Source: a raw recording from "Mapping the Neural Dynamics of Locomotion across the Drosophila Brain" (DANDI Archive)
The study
The authors image the whole brain of head-fixed adult female Drosophila for 30 min by volumetric two-photon microscopy while each fly walks or rests freely on a tracked ball, to ask where activity relates to starting to walk, forward speed and turning.

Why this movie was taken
It is one of many flies recorded for brain-wide mapping; this 80.33 s excerpt (152 volumes, 1.9 per second) is from a stretch with highly variable ball movement and may be uneventful. All neurons express GCaMP6f (nSyb-Gal4; brighter is more calcium). Dorsal is up, optic lobes at the sides; the picture may be mirrored. Top left: raw fluorescence averaged through depth, not motion corrected, 2.01 µm pixels. Others: motion-corrected, high-pass filtered, z-scored, atlas-aligned activity in anterior (top right), middle (bottom left) and posterior (bottom right) slabs, smoothed in space and over 3 frames. Mottling is photon noise; single neurons are not resolved. No stimulus. Forward walking (2 s means): about 2-4, 12-24, 28-30, 36-40, 44-48, 62-64 and 72-80 s, otherwise mostly rest; turning is fastest at 16-24 and 74-76 s.

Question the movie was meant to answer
Does activity in any part of the brain change with walking, rest or turning, and if so where and when?

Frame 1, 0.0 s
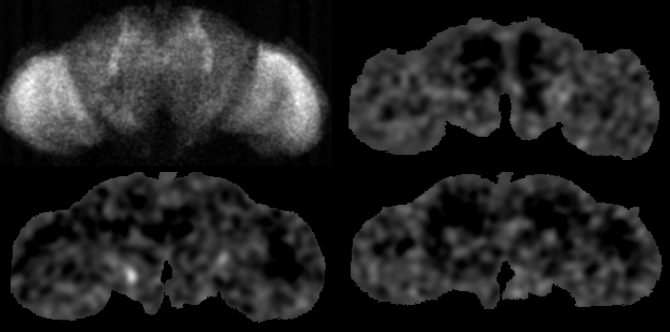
The fly's central brain sits between two large optic lobes, with the oesophagus passing through the hole near the ventral midline. Nearly every neuron carries GCaMP6f, so each patch of signal pools calcium from many neurites and reports the summed activity of a neuropil, not of single cells. The strong raw fluorescence of the optic lobes mainly reflects dense, well-labelled neuropil, so it cannot be read as high visual activity; the paired dorsal streaks are probably mushroom body lobes.

The brain sends walking commands down descending neurons to leg circuits in the ventral nerve cord, and receives ascending reports of movement in return. Other work finds that walking raises activity across much of the brain, while turning engages more lateralised premotor regions. The recording tests this with spontaneous bouts, and GCaMP and the three-frame smoothing blur onset by a second or more.

The fly is probably at rest, just before a short walk at about 2 s. The brain is in a low state: dorsal neuropil beside the midline lies below its own average in all three slabs. One ventral focus beside the oesophagus stands out in the middle slab, with a weaker one across the midline. They are not mirror-matched, so they may be local activity or noise.

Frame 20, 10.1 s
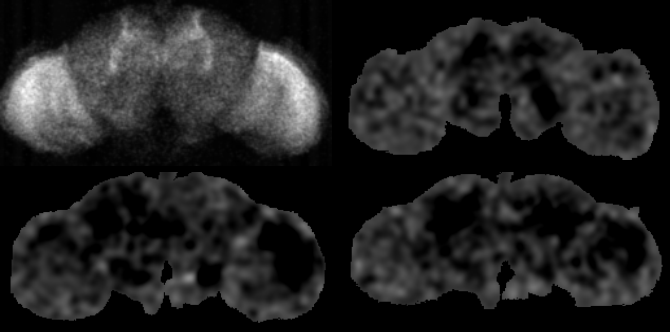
The brain rises out of its low state during the short walk and sinks back once the fly stops. At 3.2 s, activity climbs in all three slabs, but only to about its own average: the low dorsal neuropil and the low patches in both optic lobes, larger in one, mostly fill in, while posterior dorsal neuropil on one side stays low. By 5.3 s these areas are largely low again, and they stay so through rest to 10.1 s. This fits the global walking-related rise known from other flies [PMC10168698], probably a mix of motor drive, ascending feedback from the legs and arousal. One bout cannot separate these, and residual brain movement could contribute.

The rest state is not uniform. The ventral focus present at 0.0 s weakens but is still there at 3.2 s, outlasting the smoothing, so it was probably not just noise. After the walk, ventral neuropil on the other side of the oesophagus holds a small active spot next to a markedly low patch from 4.3 s onward. That lasting asymmetry may be local activity, or slight tissue displacement beside the oesophagus.

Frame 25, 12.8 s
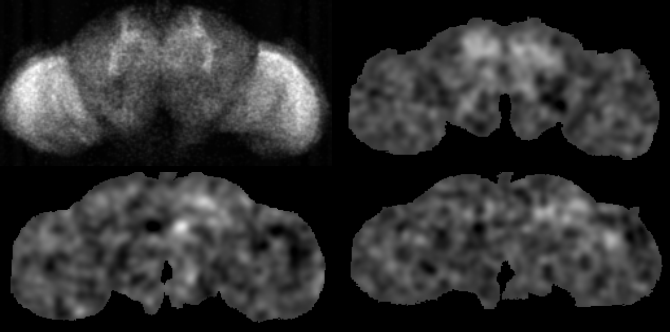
The brain leaves its resting state as the second walk begins, and this time the rise is concentrated in the dorsal brain. Through 11.2 s the dorsal neuropil stays low. The low areas start to shrink at 11.7-12.2 s, and at 12.8 s activity jumps in anterior dorsal neuropil on both sides of the midline, probably superior protocerebrum and the mushroom body lobes. The low optic-lobe patch largely fills in too. A second bout with the same reversal strengthens the link to walking, but smoothing and 2 s behaviour averages cannot show whether activity leads movement.

Deeper, the rise is lopsided: the middle and posterior slabs brighten more in dorsal neuropil on one side, with a bright spot beside the midline facing a dark one across it. This could be steering-related drive before the faster turning at 16 s, but sideways brain movement could also produce such a pair.

The ventral low patch beside the oesophagus fills in as well, so it probably reflected the resting state rather than fixed displacement.

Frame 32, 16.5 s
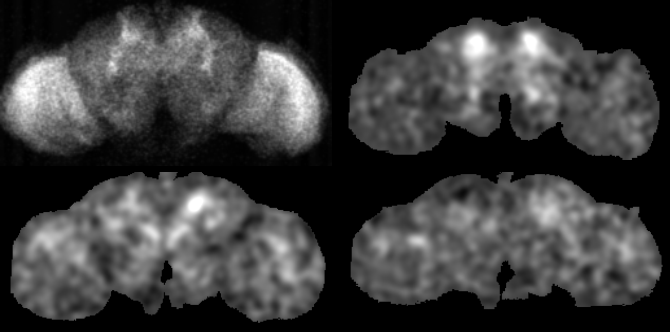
The brain's activity pulses as the fly walks, nearly stops and walks again. The dorsal rise peaks at 13.3 s, fades at 13.8 s and is gone by 14.9 s, when dorsal neuropil on one side sits below average in the deeper slabs. Over this lull (14-16 s) the fly's forward speed averages only 0.7 mm/s, against 4.6 mm/s just before, so the pulse probably ends because walking nearly stops, not because the brain adapts during steady walking. Both optic lobes lag: they are highest near 13.8 s and stay slightly above average as central activity drops.

A second pulse begins at 16.0 s and is strong at 16.5 s, as walking resumes at 4.7 mm/s. It concentrates in two mirror-matched anterior dorsal foci with tracts of signal running ventrally, probably the mushroom body vertical lobes and adjoining protocerebrum. In other flies, dopaminergic input to these lobes tracks walking [PMC10168698]. A brain shift could contribute.

One deeper dorsal focus returns on the same side in both pulses, so that asymmetry is not specific to the faster turning from 16 s. The earlier dark spot facing the midline focus fills in while the focus brightens, making simple sideways displacement less likely.

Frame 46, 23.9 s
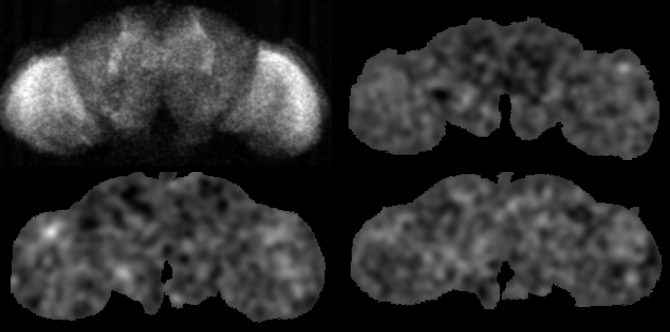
The fly's brain stays active for over six seconds through its fastest turning (mean 130 degrees/s at 20-22 s), while the balance tilts from anterior dorsal neuropil toward the optic lobes. The paired anterior foci dim from 17.0 s, yet anterior dorsal neuropil stays above average until about 21 s, and midline neuropil, probably central complex, rises again at 20.7-21.3 s. Dorsal optic-lobe neuropil in the middle slab is raised on both sides by 17.0 s, gathers into a compact focus on one side from 18.1 s and a longer band on the other, holds to 22.9 s and weakens at 23.9 s. With no stimulus, this is probably self-motion input to visual circuits; in other flies, octopamine signal linking the optic lobes to neuropil around the oesophagus follows walking [PMC10168698]. The brain shifts sideways by only about a micrometre here, so tissue displacement explains it less well, though a depth shift remains possible.

In the posterior slab, dorsal activity favours one side at 19.2 and 21.3 s and the other at 20.2 and 22.9 s. This may follow changing turn direction, but without signed turning data it could be noise.

By 23.9 s, as the bout ends, anterior and middle dorsal neuropil falls below average again, repeating the earlier return to the resting state.

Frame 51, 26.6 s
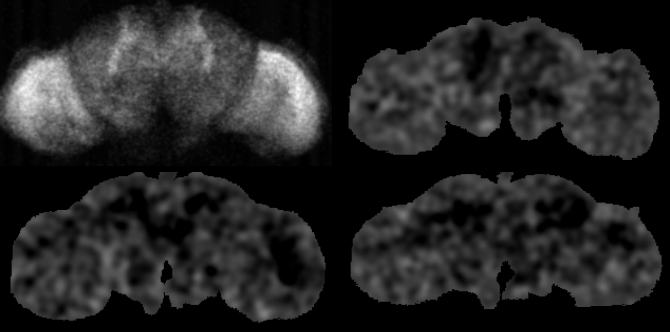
The brain sinks into its resting state after the fly stops walking at about 24 s, and different regions bottom out in turn. Anterior dorsal neuropil is near its lowest by 25.0 s, posterior dorsal neuropil follows at about 25.5-26.1 s, and midline, ventral and optic-lobe neuropil in the middle slab are still falling at 26.6 s. The posterior slab ends with low areas on both sides of the midline, larger on one side, probably in superior protocerebrum and perhaps the mushroom body calyces.

This takes over two seconds, longer than GCaMP6f decay and smoothing alone should need, so movement-related drive or arousal probably wanes gradually. High-pass filtering can also push activity below average after a sustained rise, so the depth of the low need not mean active inhibition.

The optic-lobe focus from the turning period fades by 25.5 s, supporting its link to movement. Deep in the opposite lobe, a low patch grows from 25.0 s. Ventral anterior neuropil on one side stays near average, so the quieting is not uniform.

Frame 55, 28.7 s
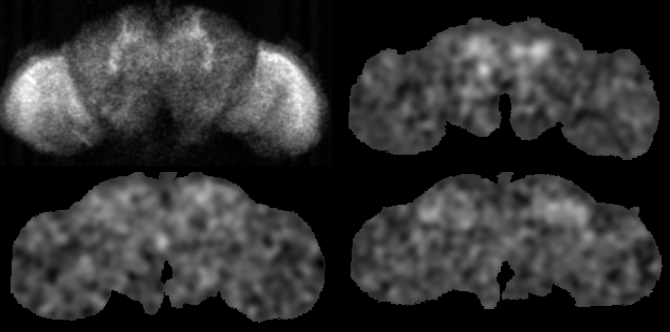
The fly's brain switches out of its resting state as the third walk begins, at about 28 s. Dorsal neuropil is still low at 27.7 s, the low areas largely fill in by 28.2 s, and by 28.7 s anterior dorsal neuropil is clearly active on both sides of the midline, the region recruited in the second walk. This climb takes about 1 s, against more than two for the fall, probably because GCaMP6f rises faster than it decays and arousal wanes slowly.

The posterior slab now rises on both sides, more broadly on one, in roughly the dorsal neuropil that was lowest at 26.6 s. The same circuits therefore seem to swing both ways with behavioural state, and the bilateral pattern makes sideways brain movement a weaker explanation, though dorsoventral or depth shifts remain possible.

The optic lobes gain no strong focus like that during fast turning. The deep low patch in one lobe clears last, between 28.2 and 28.7 s, so it probably belongs to the resting state.

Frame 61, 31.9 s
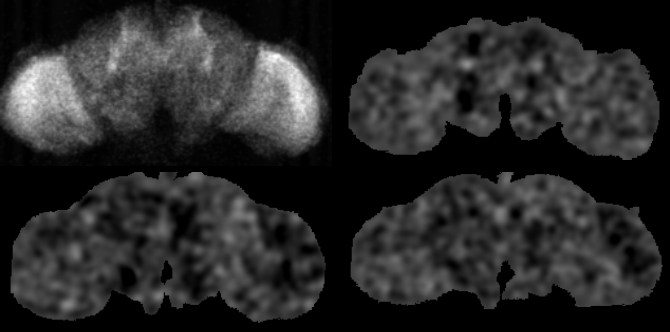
The fly's third walk drives the most evenly bilateral dorsal pulse so far, which collapses as the bout ends at about 30 s. The peak comes at 29.3 s, with dorsal neuropil high on both sides in all three slabs, although the brain as a whole rises no further than in the second walk. The posterior foci, perhaps mushroom body calyces or adjoining protocerebrum, are still strong at 29.8 s. Such symmetry suits shared movement or arousal drive better than steering, though dorsoventral or depth shifts remain possible.

The decay is uneven. Anterior activity is largely gone by 30.3 s, while one lateral dorsal focus in the middle slab peaks then and fades over the next second. Both optic lobes peak at 29.8 s, after the central brain, and fall later. A midline band dorsal to the oesophagus, probably fan-shaped body, stays relatively active through 31.4 s as its surroundings fall.

A ventral patch beside the oesophagus turns sharply low by 30.3 s, before the wider decline, and stays low. That could be local quieting, or tissue displaced by gut or proboscis movement. By 31.9 s, anterior and middle central neuropil is below average again, the posterior slab less so.

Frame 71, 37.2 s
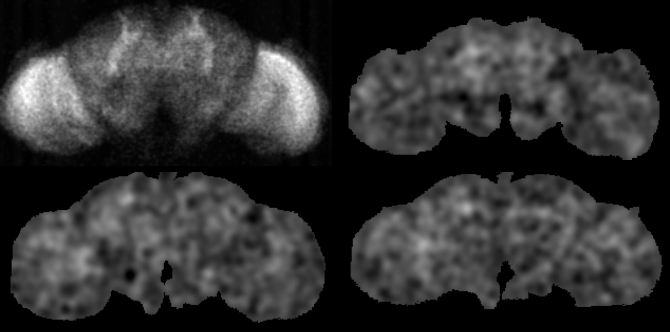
The fly's brain sinks further during this rest, then switches out of it as the fourth walk begins at about 36 s. The decline spreads for more than five seconds after walking stopped, too long for GCaMP6f decay alone, so arousal probably keeps waning; high-pass filtering may exaggerate it. Posterior dorsal neuropil turns broadly low from 34.6 s, and deep in one optic lobe the recurring low patch expands between 31.9 and 35.6 s, with a smaller low area in the other lobe. Visual neuropil therefore seems to follow behavioural state without any stimulus.

By 37.2 s activity has risen in all three slabs, including both anterior dorsal sides, and the optic-lobe low has filled in. Middle and posterior slabs rise more strongly on one side, extending into its optic lobe, perhaps through steering. A band lateral to the oesophagus stays low anteriorly, so recruitment is not uniform.

The ventral low patch persists through rest and shrinks with walking, favouring a state-related change over a fixed shift. In contrast, an anterior bright spot beside a dark column at 31.9-33.5 s could be tissue displacement.

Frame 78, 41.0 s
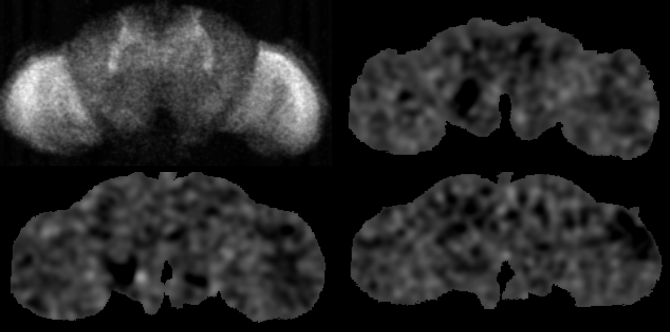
The fly's fourth walk drives another brain-wide pulse that ends before walking does on average. Anterior dorsal neuropil on both sides peaks near 37.8 s, while the posterior foci are strongest at 38.3 s, again outlasting the anterior ones as in the third walk. Different circuits may follow movement with different lags, though sequential scanning of depths could add part of a half-second offset. The one-sided rise at 37.2 s becomes bilateral, including both optic lobes, so steering now explains it less well than shared arousal or movement drive.

By 39.4 s the pulse has collapsed, and central dorsal neuropil sinks below average by 39.9 s. The fly probably slowed or paused before 40 s, which 2 s means would hide.

The ventral low patch beside the oesophagus shrinks at the peak and regrows from 39.4 s, with a fainter partner across the midline. A sharp new low in anterior ventral neuropil and another along one posterior optic-lobe edge appear by 40.4 s; the edge one especially suggests tissue shift as posture changes.

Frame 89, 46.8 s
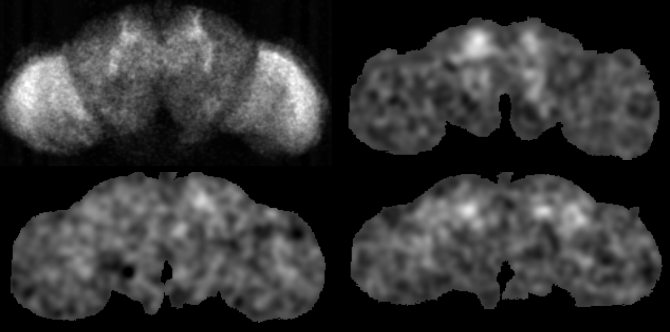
The fly's brain passes through another deep resting low and leaves it in two steps as the fifth walk begins. During rest, low activity spreads through posterior dorsal neuropil by 43.1-43.6 s, and lows deep in both optic lobes expand from 42.0 s, at first larger in one. These persist at 44.7 s, although average walking starts at about 44 s; forward speed is only 1.4 mm/s over 44-46 s, so the fly may have begun late or slowly, and GCaMP6f and smoothing add lag.

By 45.8 s most lows have filled in, with small bright spots in ventral neuropil beside the oesophagus. The dorsal pulse is strong by 46.8 s, with paired anterior foci and bilateral posterior foci, while the middle slab again favours one dorsal focus. The ventral spots coincide with the largest brain shift so far, nearly 2 µm for one volume at 45.8 s, so displaced tissue as the fly moves off is a likelier cause than early premotor activity.

The sharp anterior ventral low lasts through rest, shrinks by 45.8 s and clears by 46.8 s, so it follows behavioural state. Local quieting or reversible, posture-linked tissue movement could each explain that.

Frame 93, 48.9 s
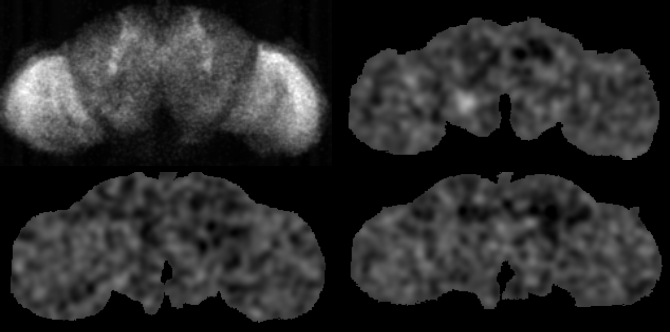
The fly's fifth walk ends with a fast collapse of the brain-wide pulse. Dorsal neuropil stays high in all three slabs at 47.3 s, with posterior activity broad on both sides, but most of it fades by 47.9 s. Anterior and middle dorsal neuropil falls below average by 48.4 s, and the posterior slab follows at 48.9 s, with lows in roughly the neuropil that was most active. This swing takes about 1.5 s, quicker than the drawn-out decline after the second walk, so the fly probably stopped abruptly. High-pass filtering may deepen the undershoot.

One region escapes the fall. Anterior ventral neuropil on one side of the oesophagus, perhaps the antennal lobe, rises at 47.9 s and sharpens into a compact focus that holds through 48.9 s, with no equal partner opposite. Local sensory or stopping-related activity could explain it, as could tissue displacement by a head or proboscis movement; without an odour or touch stimulus its cause is unclear.

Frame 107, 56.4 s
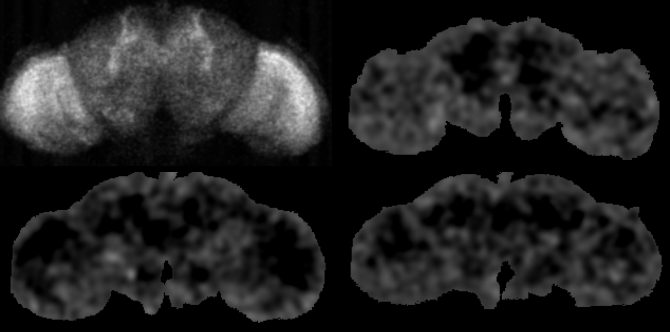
The fly's brain reaches another broad resting low, about as deep as the one before the second walk, more than eight seconds after the fifth walk stopped, but not by a smooth decline. Posterior dorsal neuropil falls first, by 50.0 s, and middle-slab lows appear in both optic lobes by 51.6 s. At 53.2 s most of these lows shrink, then activity drops again from 53.7 s, and by 56.4 s dorsal neuropil is low on both sides in all three slabs. The brief recovery falls within a small recorded movement (0.6 mm/s forward and 11 degrees/s turning, averaged over 52-54 s), so it is probably a weak version of the walking response.

The optic-lobe low, in earlier rests larger in one lobe, is now nearly equal in both, so shared state-dependent drive to visual neuropil explains it better than a local shift. Ventral and lateral central neuropil in the middle slab stays closer to average, so the quieting remains regional. GCaMP6f decay is far too fast to explain this late deepening, though slow baseline drift could contribute.

The anterior ventral focus weakens by 50.0 s, flickers faintly and is gone by 53.7 s, so it was a transient near stopping.

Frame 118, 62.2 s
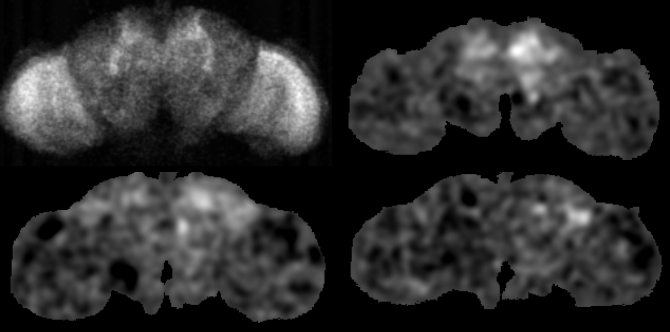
The fly's brain stays at its resting low through its longest rest, then switches abruptly as the sixth walk begins at about 62 s. Dorsal and optic-lobe neuropil remain mostly low through 60.6 s. The one exception is a partial easing of one dorsal side and the midline at 59.1-59.6 s, which lapses by 60.6 s. Raw fluorescence shows it as a single-volume rise, so it is a small transient, perhaps a leg adjustment, with no steady build-up of arousal before the walk.

The pulse starts on that same side, faintly at 61.2 s and clearly at 61.7 s, when the other side is still near average. By 62.2 s anterior dorsal neuropil is strongly active on both sides, but more so on the leading one, probably including the mushroom body vertical lobe. Middle-slab activity favours that side too, and the posterior foci lie almost wholly there, so steering-related or otherwise lateralised drive may add to the shared pulse. Earlier one-sided onsets became bilateral, so this may be transient. With 2 s behaviour means, the first rise cannot be placed before or after the first step.

The optic lobes recover only partly, so central neuropil leads visual neuropil. A ventral middle-slab low sharpens beside the oesophagus; local quieting or tissue displacement could explain it.

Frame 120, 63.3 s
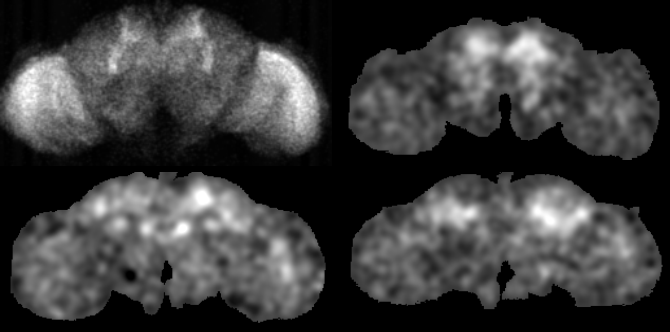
The fly's sixth walk recruits both sides of the brain within about a second, so the lopsided onset was mostly a one-sided head start. Anterior dorsal foci are strong on both sides by 62.8 s, then spread ventrally. Posterior dorsal neuropil lights up mainly on the leading side at 62.8 s and on both by 63.3 s, though still less on the late side. Shared movement or arousal drive probably dominates, with steering perhaps adding the bias; smoothing cannot tell an earlier start from a larger response.

In the middle slab, a focus beside the midline, perhaps at the edge of the central complex, gains a weaker partner across it. Both optic lobes recover from their low, and one develops a lateral band, probably self-motion or state-related input to visual neuropil.

The ventral low beside the oesophagus shrinks steadily, as in earlier walks, so it follows behavioural state; local quieting or reversible tissue movement still fits.

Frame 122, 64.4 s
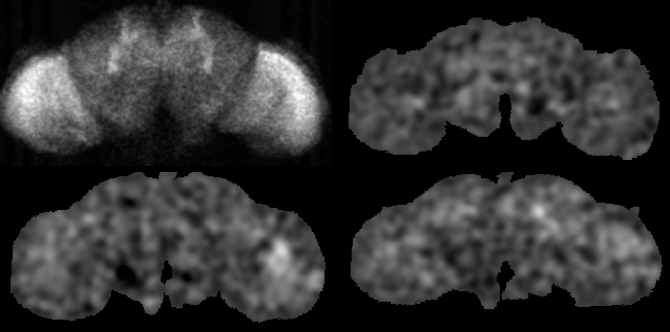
The fly's sixth walk ends with the central brain's pulse collapsing within about a second, close to the limit set by GCaMP6f decay and smoothing, so movement or arousal drive probably switched off abruptly. Anterior dorsal neuropil loses about half of its rise by 63.8 s and is near average at 64.4 s. The posterior foci outlast it again, still clear at 63.8 s, with one small focus left on the leading side.

Both optic lobes run later. They are still rising at 63.8 s while dorsal neuropil falls, more strongly on the leading side, where a middle-slab band remains a compact focus at 64.4 s. Both lobes also lagged after earlier walks, and the lag holds within one slab, so scan order cannot produce it. Visual neuropil may receive slower, neuromodulator-like drive, or respond to small movements during stopping, since turning still averages 11 degrees/s over 64-66 s; the one-sided excess could also be tissue shift.

The ventral low beside the oesophagus re-expands from 63.8 s and gains a smaller partner across the midline, as after the fourth walk. This repeat ties it to stopping, but quieting and posture-linked movement both still fit.

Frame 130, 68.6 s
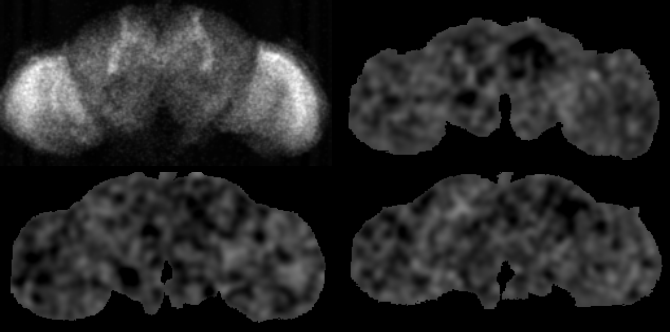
The fly's brain settles back into rest after the sixth walk, but different circuits quiet at different times. The leading-side optic-lobe focus is still strong at 64.9 s, dims to a thin band by 66.0 s and is gone by about 67 s. It outlasts the walking pulse by over two seconds, longer than GCaMP6f decay alone should need. The fly is not fully still: turning averages 11-14 degrees/s over 64-68 s, against 1-3 in most rests, so continued small movements are a good candidate beside slow neuromodulatory drive.

Midline neuropil dorsal to the oesophagus, probably central complex, falls low at 66.0-66.5 s. Posterior dorsal neuropil on both sides stays near or above average around this low midline, and raw fluorescence jumps by about 10% for one volume at 67.0 s in dorsal neuropil on both sides, probably marking such a movement.

By 68.6 s the former leading side turns low in anterior and posterior dorsal neuropil, while a posterior focus lingers opposite. This reversed asymmetry could be rebound, undershoot from filtering, or tissue shift, since it appears within about half a second. The ventral low beside the oesophagus persists through rest.

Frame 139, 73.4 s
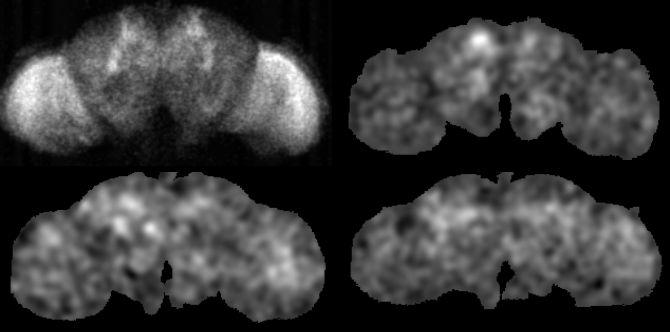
The fly's brain sinks to another resting low, then switches into its seventh walk, which begins at about 72 s. The posterior focus left after the sixth walk fades by 69.2 s, and the one-sided anterior low spreads across the midline by 70.2 s. The reversed asymmetry at 68.6 s was therefore probably uneven quieting, not a lasting rebound. The lows ease first in anterior neuropil, near average by 72.4 s, while parts of the middle and posterior dorsal neuropil stay low.

By 73.4 s activity is raised in all three slabs. A compact anterior dorsal focus, perhaps a mushroom body vertical lobe, and several middle-slab foci favour the side opposite the sixth walk's leader, so the onset bias is not fixed by anatomy. Both optic lobes rise too, just before the fastest turning, which fits shared movement drive with possible steering input; signed turning data would be needed to test that. The ventral low beside the oesophagus persists through rest and nearly clears, again following behavioural state.

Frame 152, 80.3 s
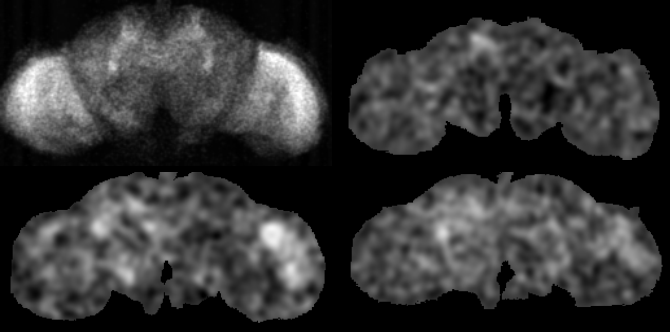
The fly's seventh walk drives two brain-wide pulses, and the lull between them falls where forward walking nearly stops (mean 0.7 mm/s over 74-76 s) although turning is at its fastest in this bout. The first pulse fades by 74.5 s, and central neuropil is close to average at 75.0-75.5 s, still above its resting level, with a weak posterior dorsal focus on one side and some optic-lobe signal left. As in the lull near 15 s, central activity follows forward speed more than turning. The residual optic-lobe signal could reflect turning or just slower decay, and 2 s means and GCaMP lag blur both.

By 76.6 s paired anterior dorsal foci and both optic lobes are strongly active, and one lobe reaches its highest level of the recording. Central activity favours the opposite side at 77.7-78.2 s, and posterior foci are bilateral at 79.3 s, so lateral bias changes within a bout.

By 80.3 s anterior activity has largely collapsed, but deeper dorsal neuropil on the favoured side stays above average, and the lobe that outlasted the sixth walk keeps its focus. The recording ends within half a second of the last walking data, so this may be only the usual optic-lobe delay; it cannot show that the lobe outlasts walking.

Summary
The fly's brain sends walking commands through descending neurons to leg circuits in the nerve cord and receives ascending movement reports. Pan-neuronal GCaMP6f shows the summed calcium of each neuropil. Over 80 s this brain alternated between a low resting state and brief, widespread pulses. Dorsal neuropil, probably superior protocerebrum and mushroom body, rose to about average in the first short walk (3.2 s) and well above it around 12.8-13.3, 16.5, 28.7-29.8, 37.2-38.3, 46.8-47.3, 62.2-63.3, 73.4 and 76.6-79.3 s. Pulses usually built within about a second. The lulls at 14.9 and 75.5 s fall where forward speed drops to 0.7 mm/s, so activity followed speed within bouts.

During rest, dorsal and optic-lobe neuropil on both sides fell below average, as at 10.1, 26.6, 43.6 and 56.4 s. Waning arousal may contribute, although high-pass filtering can deepen these lows. The optic lobes joined the pulses but peaked and decayed later than dorsal neuropil.

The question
Yes for walking and rest. Dorsal neuropil on both sides is low at 0.0 and 26.6 s and strongly active at 63.3 s, and every walking bout brings at least one rise, also in raw fluorescence. The brain usually shifts by well under a micrometre and at most about two, with little relation to the pulses, so in-plane movement is unlikely to explain them; depth shifts could add.

For turning the answer is partial. Anterior dorsal activity follows forward speed (r about 0.86) more than turning (0.73), while the optic lobes lean the other way (0.73 and 0.81), with foci during the fastest turning at 18-23 s. Speed and turning rise together, and the optic lobes' slower decay could mimic this difference. Unsigned 2 s behaviour averages also hide turn direction and whether activity leads walking.

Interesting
1. Both optic lobes run late: they decay roughly 0.5-1 s after dorsal neuropil in the same slab after several walks (as at 29.8-31 and 63.8-65 s), and three other flies of the dataset show the same order. Slow octopaminergic drive or continued small movements could sustain them. Confidence in the lag is moderate to high, in its cause low. Silencing octopamine neurons while imaging with a calcium-insensitive red marker would test this.

2. Rest is not uniform. Brief rises at 53.2 and 67.0 s fall in periods with small recorded movements, while one at 59.6 s lasts a single volume before the low returns. Small leg movements explain these better than slow arousal building toward a walk. Confidence is moderate; high-speed leg video would settle it.

3. A ventral patch beside the oesophagus goes low around several stops (30.3, 39.4-41.0, 63.8 s) and shrinks during walks, but it stays near average just after the fifth walk. Local quieting or posture-, gut- or proboscis-linked displacement could cause it. A red structural marker with proboscis video would distinguish them.

